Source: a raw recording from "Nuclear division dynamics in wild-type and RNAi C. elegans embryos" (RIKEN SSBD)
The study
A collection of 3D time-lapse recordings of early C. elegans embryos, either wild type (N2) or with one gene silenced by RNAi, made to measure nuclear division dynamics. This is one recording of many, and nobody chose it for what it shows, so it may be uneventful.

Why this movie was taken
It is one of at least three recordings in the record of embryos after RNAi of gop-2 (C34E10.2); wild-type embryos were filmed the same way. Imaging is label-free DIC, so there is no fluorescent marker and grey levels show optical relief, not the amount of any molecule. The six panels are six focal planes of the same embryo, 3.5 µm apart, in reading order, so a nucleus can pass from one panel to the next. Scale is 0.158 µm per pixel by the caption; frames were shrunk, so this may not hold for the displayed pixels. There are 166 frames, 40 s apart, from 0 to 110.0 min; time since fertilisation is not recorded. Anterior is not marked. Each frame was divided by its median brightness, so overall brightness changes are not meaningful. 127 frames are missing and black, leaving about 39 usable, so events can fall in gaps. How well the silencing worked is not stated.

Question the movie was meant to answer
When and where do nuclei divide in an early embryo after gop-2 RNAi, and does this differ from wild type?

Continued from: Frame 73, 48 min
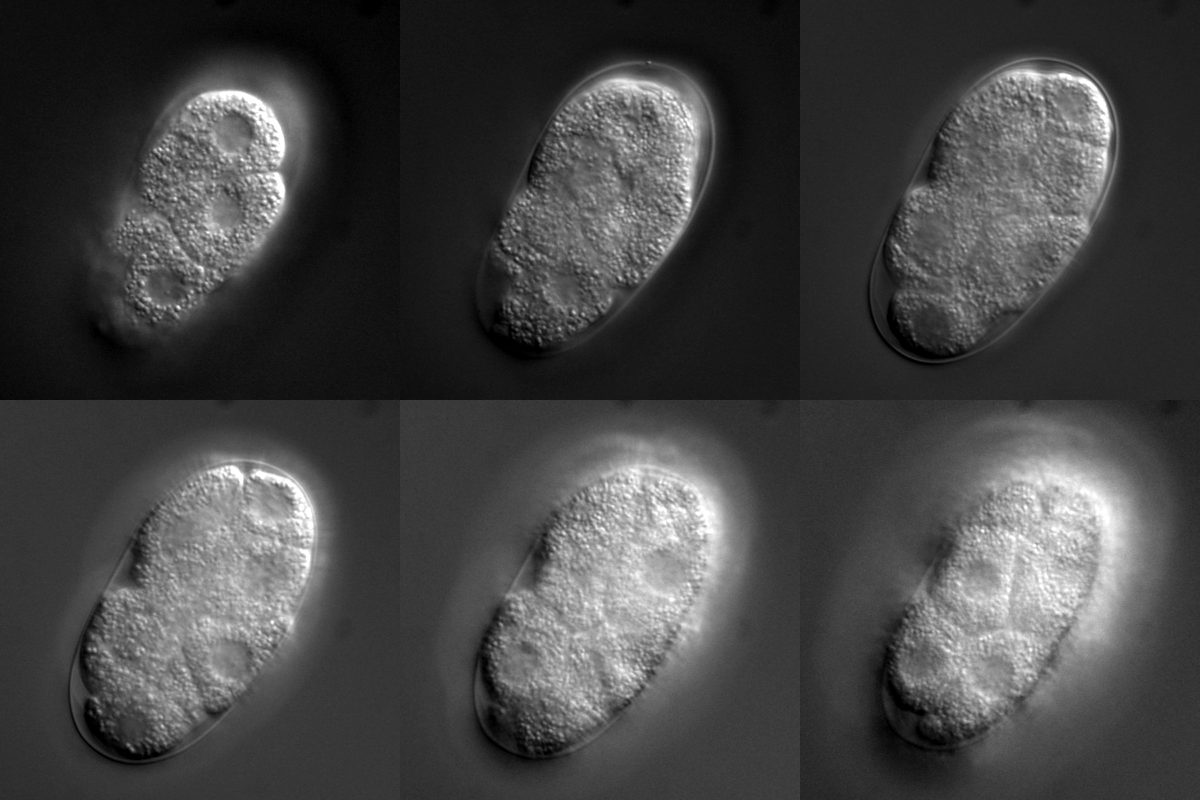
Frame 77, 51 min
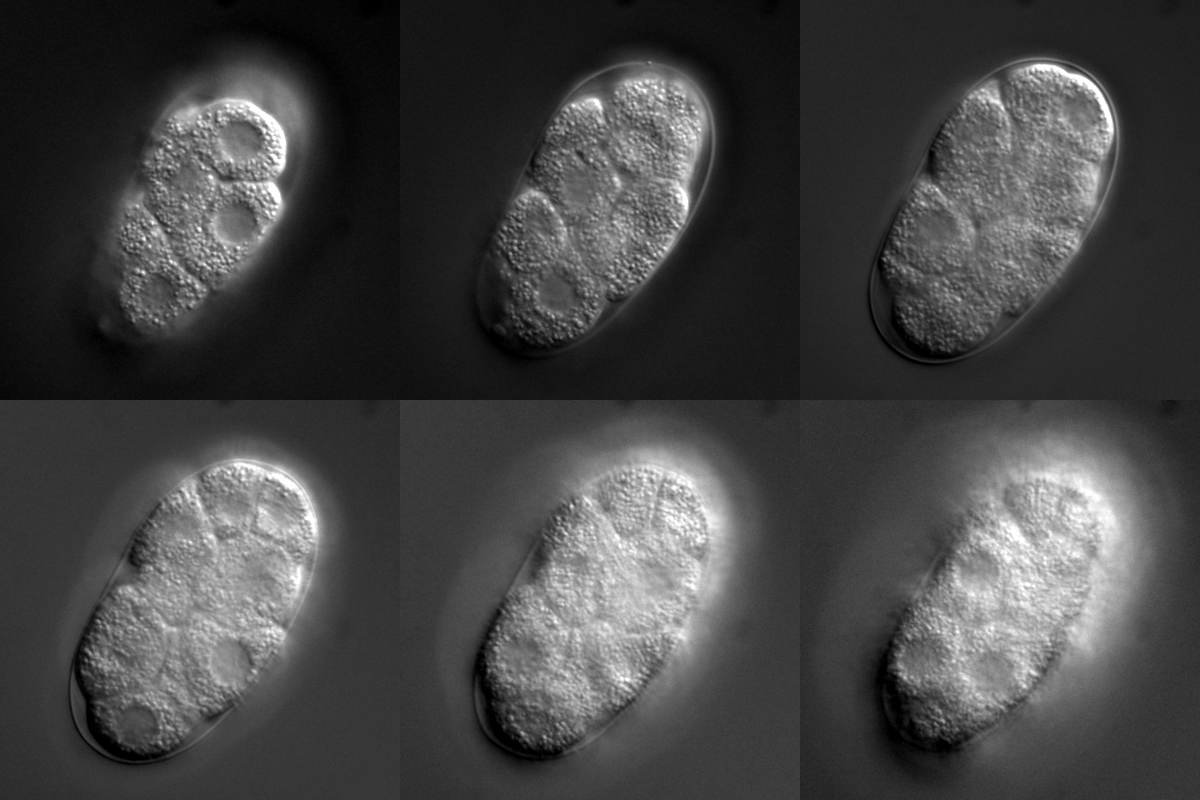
The presumed MS and E cells have probably completed the division they entered by 48 min, taking the embryo to about 14 cells. Along their flank two bounded cells now meet at the earlier notch, and a nucleus lies on the anterior side of it in the third plane with a fainter one on the posterior side. Another nucleus has appeared in the second plane within the former MS territory. At the posterior tip, a membrane in the fourth plane now separates P3 from a neighbour that holds its own nucleus, which could be the more posterior E daughter. The notch may therefore separate MS descendants from an E daughter rather than mark the MS furrow itself, but no furrow was filmed.

In the first plane, the two nuclei nearest the posterior have visibly enlarged and sharpened, as expected for interphase import. Their cells remain rounded, with a deep cleft between them.

At the anterior tip, one nucleus fades from the third plane and appears in the fourth, while its shallower neighbour sharpens in the second, so at least one cell has shifted in depth. P3 has not clearly divided. Divisions continue after gop-2 RNAi without gross arrest.

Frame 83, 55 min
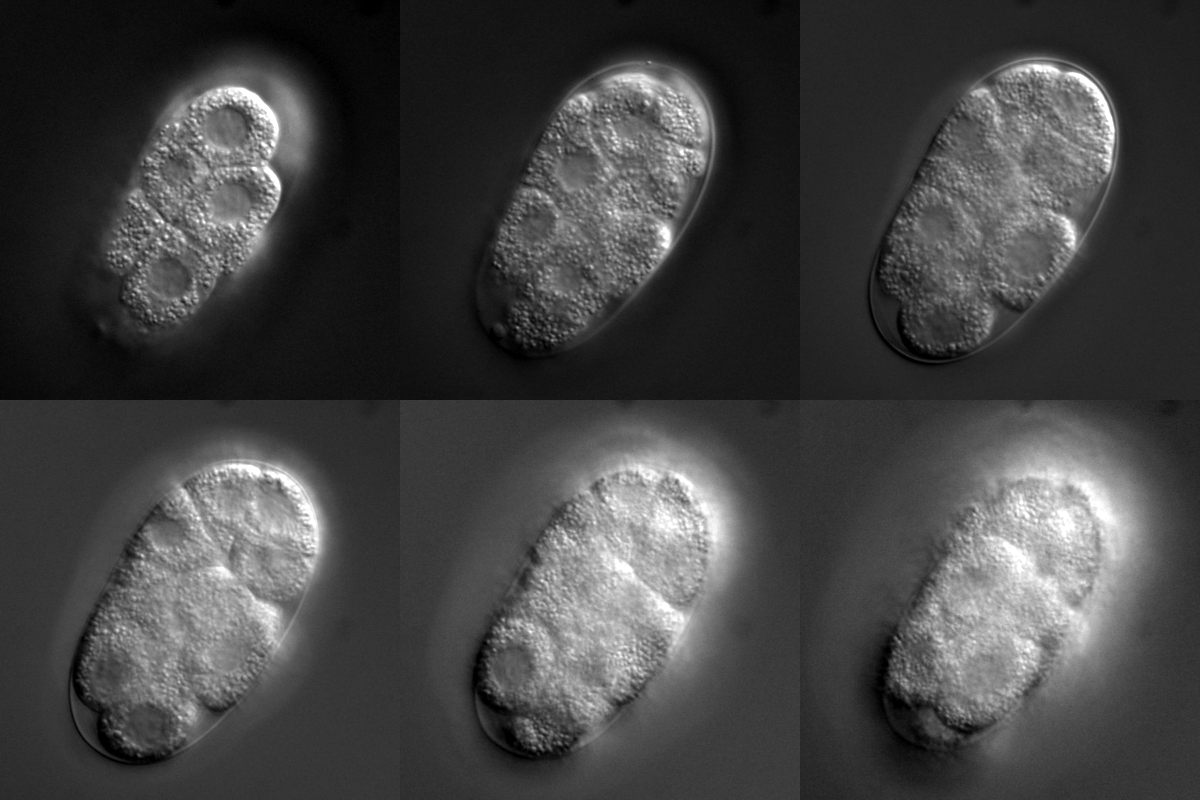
The AB-lineage cells sampled here still appear to be between mitoses, while cells at the posterior have probably divided or reorganised. Two large, crisp nuclei persist in the posterior half of the first plane and another is sharp nearer the anterior, so this next round has not visibly begun there.

Posteriorly, the membrane pattern has been rebuilt: the lengthwise partition seen in the fourth plane is gone, and a strong boundary now sets off smooth clearings separated by an oblique partition. Division of C or P3 would fit wild-type timing, but no furrow or nuclear loss identifies the mother, and neighbour rearrangement remains possible.

The flank nucleus has moved from the fourth to the third plane, and several others also appear shallower. This coordinated shift suggests rolling or focus drift, and weakens my earlier idea that anterior cells were actively sinking. The anterior-tip and flank cells now stand out as rounded lobes separated by a deep cleft, with their nuclei intact, so rounding alone does not show mitosis. No gross arrest is evident.

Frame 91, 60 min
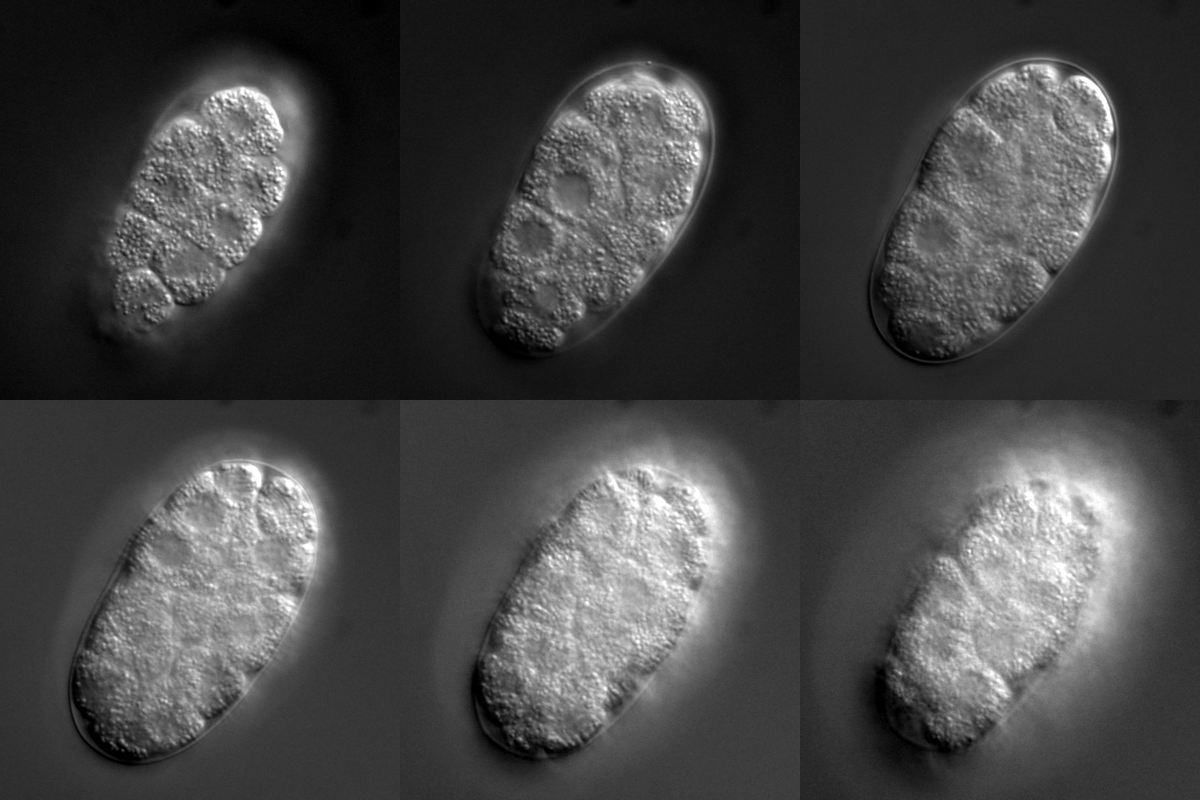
The AB lineage has probably completed another largely synchronous mitosis, AB8 to AB16, taking the embryo into the low-to-mid twenties of cells if the lineages behave normally. The crisp nuclei that marked large cells in the first plane at 55 min are gone, replaced by more, smaller cells with small or indistinct nuclei, as expected for recently rebuilt envelopes. The anterior-tip and flank lobes have lost their large nuclei and flattened together, closing the deep cleft. Their rounding at 55 min may therefore have been early mitotic after all, with cortical tension since relaxed.

Two neighbouring cells opposite that flank keep large, round nuclei in the second plane, so they are still between mitoses, possibly as slower non-AB cells. Small cells now line the posterior tip where large profiles lay, and a lengthwise boundary crosses the deepest plane. C or P3 division is possible, but neighbour rearrangement is not excluded. AB rounds roughly 15 minutes apart still show no gross slowing after gop-2 RNAi.

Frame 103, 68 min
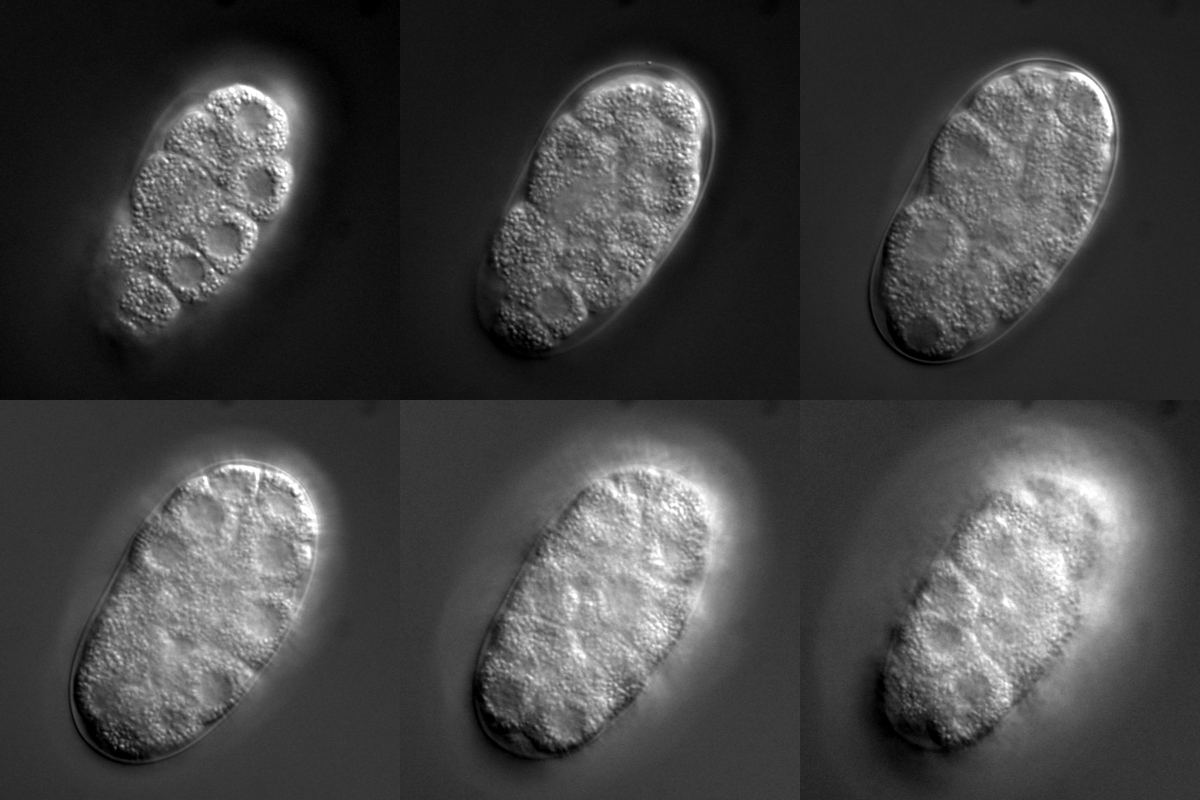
One of the two slower flank cells has entered mitosis, while the newly divided AB descendants have returned to interphase. The nucleus of the more posterior flank cell swelled until 64 min. By 68 min its crisp boundary has given way to a broad, irregular clearing in the first two planes, with no matching nucleus in the plane below. Envelope breakdown and spindle assembly therefore explain this better than a depth shift, although no spindle or furrow is resolved. Its anterior neighbour keeps a large nucleus, now clearest in the third plane, so the two cells are slightly out of step. They lie where the presumed MS divided, so they are probably its daughters. In wild type these have a cycle of 22 to 24 minutes (PMC4152275), which would place their division about now.

Along the opposite side, small, indistinct nuclei have become crisp and round in a row of presumed AB descendants, consistent with envelope rebuilding and protein import. Small nuclei also sharpen toward both tips, but their germline or somatic identity is uncertain.

This asynchrony between lineages persists after gop-2 RNAi, but the identities are too uncertain for a precise timing comparison.

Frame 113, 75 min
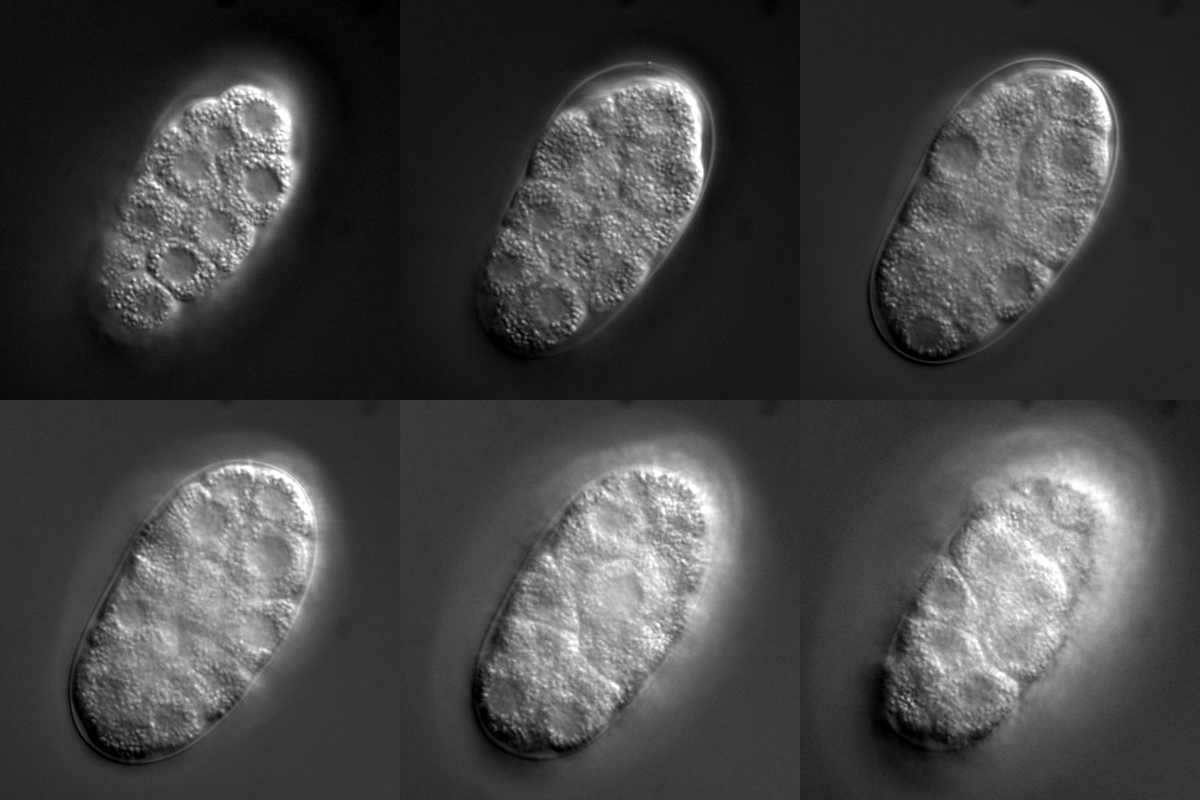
The two slower flank cells, probably the MS daughters, have divided or nearly so, while the AB descendants remain between mitoses with swelling nuclei. The more posterior flank cell, in mitosis at 68 min, had a small, rounded neighbour beside it by 70 min. By 75 min two round nuclei occupy its former territory in the first plane, so it has probably completed cytokinesis and rebuilt its envelopes within about seven minutes. Its anterior partner followed. At 70 min its large third-plane nucleus had lost its sharp outline and the cell had rounded up, and by 75 min smaller nuclei occupy that site in the second and third planes, although no furrow was seen. The deep clefts present at 70 min have relaxed, as expected when mitotic cortical tension falls.

Several presumed AB nuclei are larger, consistent with approaching their next division. Deeper in the embryo, toward the posterior, a large cell shows a broad nucleus in smooth cytoplasm. Wild-type E daughters begin to ingress around this stage (PMC4152275), but two other posterior cells with long-lasting nuclei lie closer to where E divided, so this cell may belong to another lineage, such as C. Lineage asynchrony continues after gop-2 RNAi.

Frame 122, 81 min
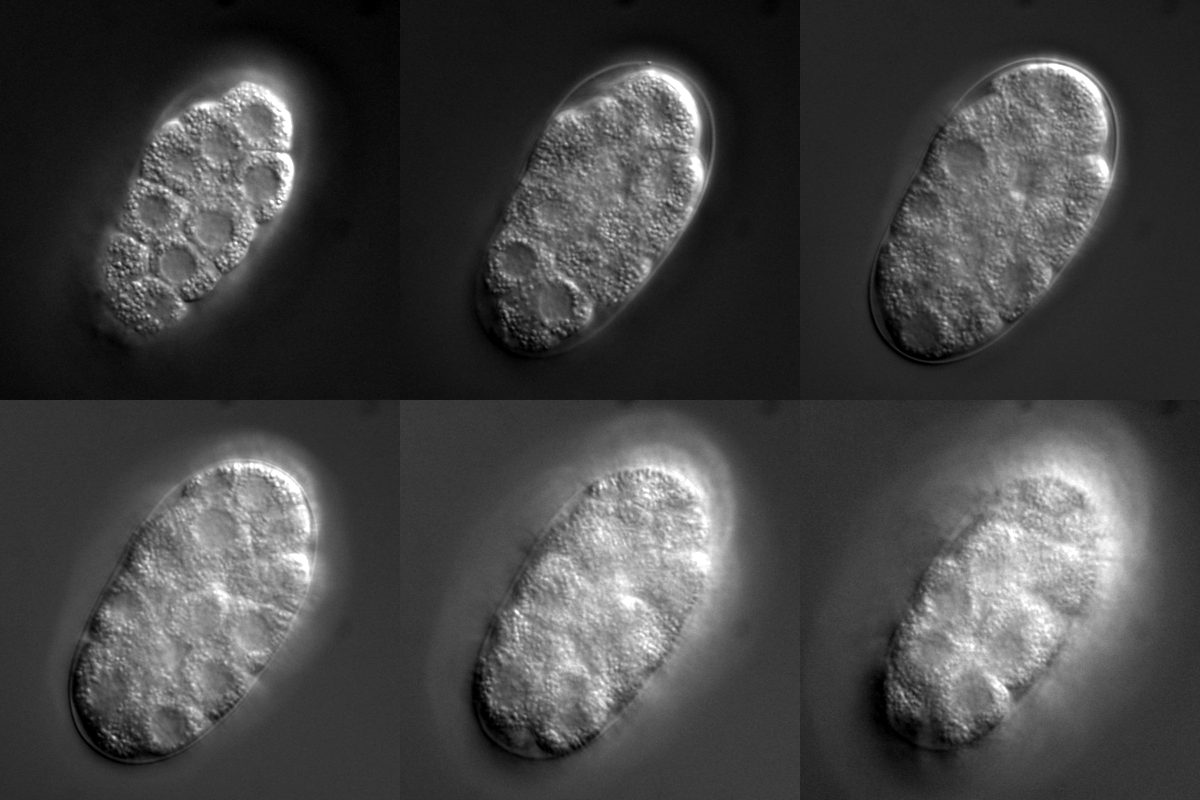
The superficial AB descendants are still between mitoses, while a posterior flank cell and probably the large deep cell have entered or passed through division. In the first plane, the nuclei remain round and the one at mid-embryo has become larger and crisper, consistent with continued import. The next AB round has therefore not visibly begun in these cells.

The more posterior of two flank cells on the side away from the presumed MS descendants still held a broad nucleus at 77 min. It was a diffuse clearing at 78 min, and by 81 min it is gone from the third and fourth planes, with a sharp cleft indenting the flank through several planes. Mitosis fits best, although a neighbour's rounding could add to the cleft. The deep cell's nucleus has also faded by 78 min without clearly reappearing in adjacent planes. These two may be the C daughters, because in wild type C descendants divide after the MS daughters and before the next AB round, but I cannot trace their birth.

Two large nuclei near the former E site stay intact, as does one deep at the anterior end. Divisions remain asynchronous, without gross arrest after gop-2 RNAi.

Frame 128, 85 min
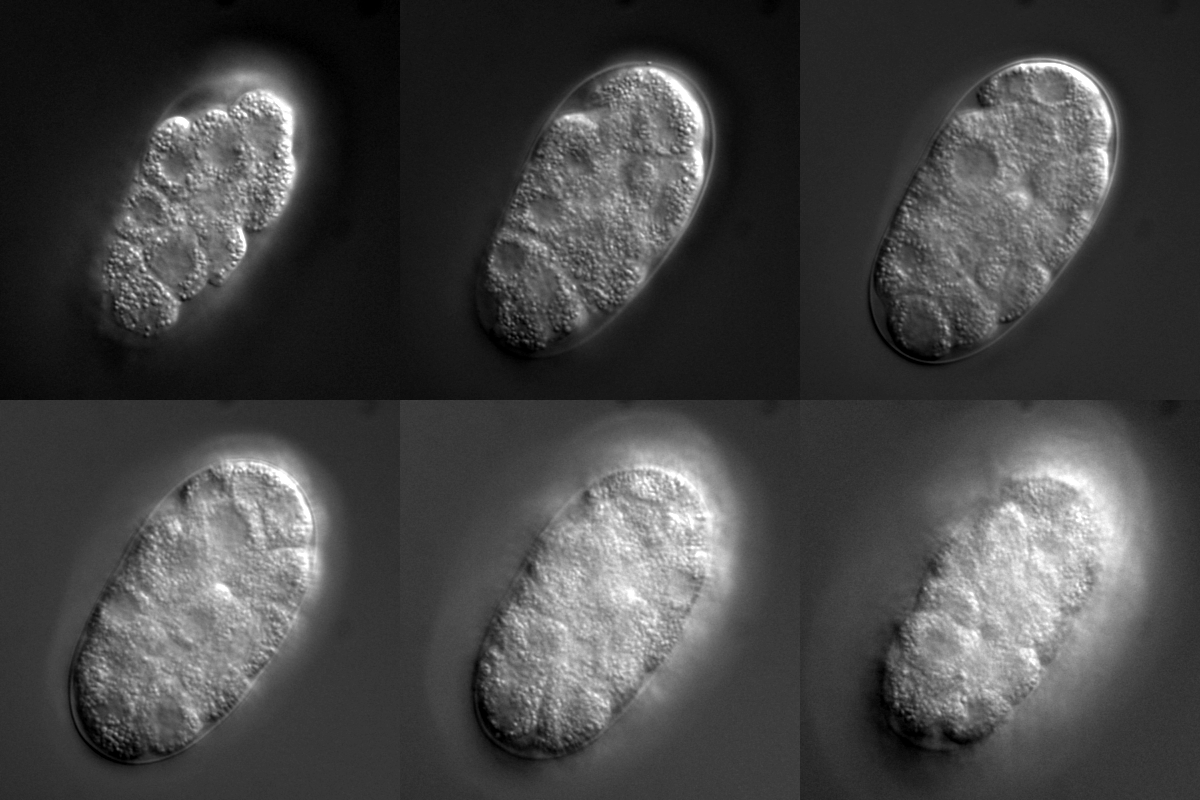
The AB lineage has probably begun its next near-synchronous mitosis, AB16 to AB32. The superficial AB descendants kept crisp, round nuclei through 82 min. By 85 min about half of the nuclei in the first plane have gone, mainly along the flank away from the presumed MS descendants, leaving broad or vague clearings without equivalent nuclei just below. Envelope breakdown fits better than a depth shift. These cells have rounded into lobes with deep clefts, as expected when mitotic cortical tension rises; some may already be past anaphase, but no spindle is resolved. A large deep nucleus at the anterior end has also gone, with smaller lobes in its place, and probably belongs to the same AB round.

This round comes about 25 minutes after the last, against roughly 15 before. The wild-type AB16 cycle is similarly long, about 28 minutes (PMC4152275), so this alone is not a delay.

The presumed MS granddaughters keep their nuclei in the first plane, as do two large cells near the former E site deeper in the posterior half. Near-synchrony within AB and asynchrony between lineages therefore both appear to persist after gop-2 RNAi.

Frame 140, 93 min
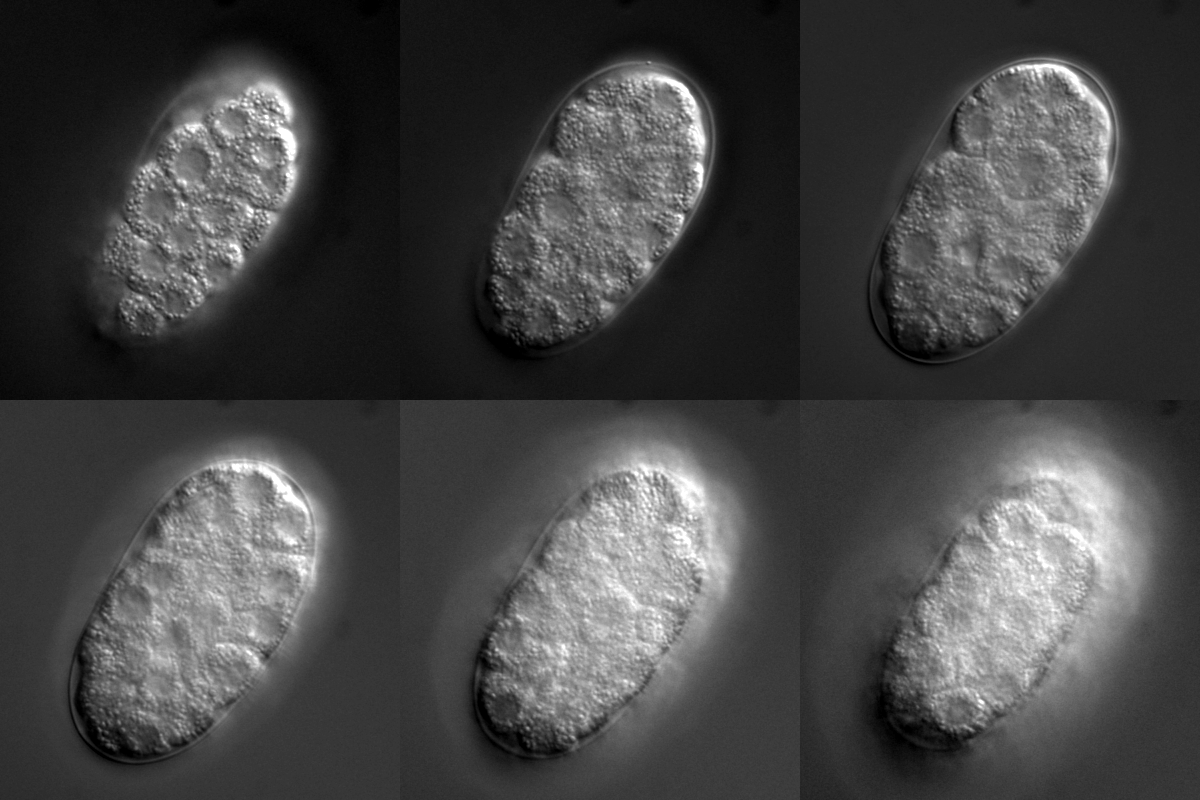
The AB lineage has probably completed the AB16-to-AB32 round, taking the embryo into the forties of cells if the other lineages behave normally. In the first plane, the vague mitotic clearings and bulging lobes of 85 min have given way to more, smaller cells, many with one small round nucleus, so envelopes have re-formed within eight minutes. The two largest nuclei in this plane are not new. They have lain in the same two cells since about 75 min, and these are probably MS granddaughters that have not yet divided. The deep clefts along one flank have mostly closed, consistent with cortical tension falling after cytokinesis and the daughters spreading against each other.

Deeper in the posterior half, a large cell shows a broad, rounded nucleus in the third plane, much bigger than those of the surface cells, so it is between mitoses in a slower lineage. Two large nuclei near the former E site had stayed intact until 85 min, so this is probably an E daughter that has moved inward, although the gap breaks the trace. Wild-type E daughters have a cycle of 40 to 42 minutes (PMC4152275). gop-2 RNAi still causes no gross arrest.

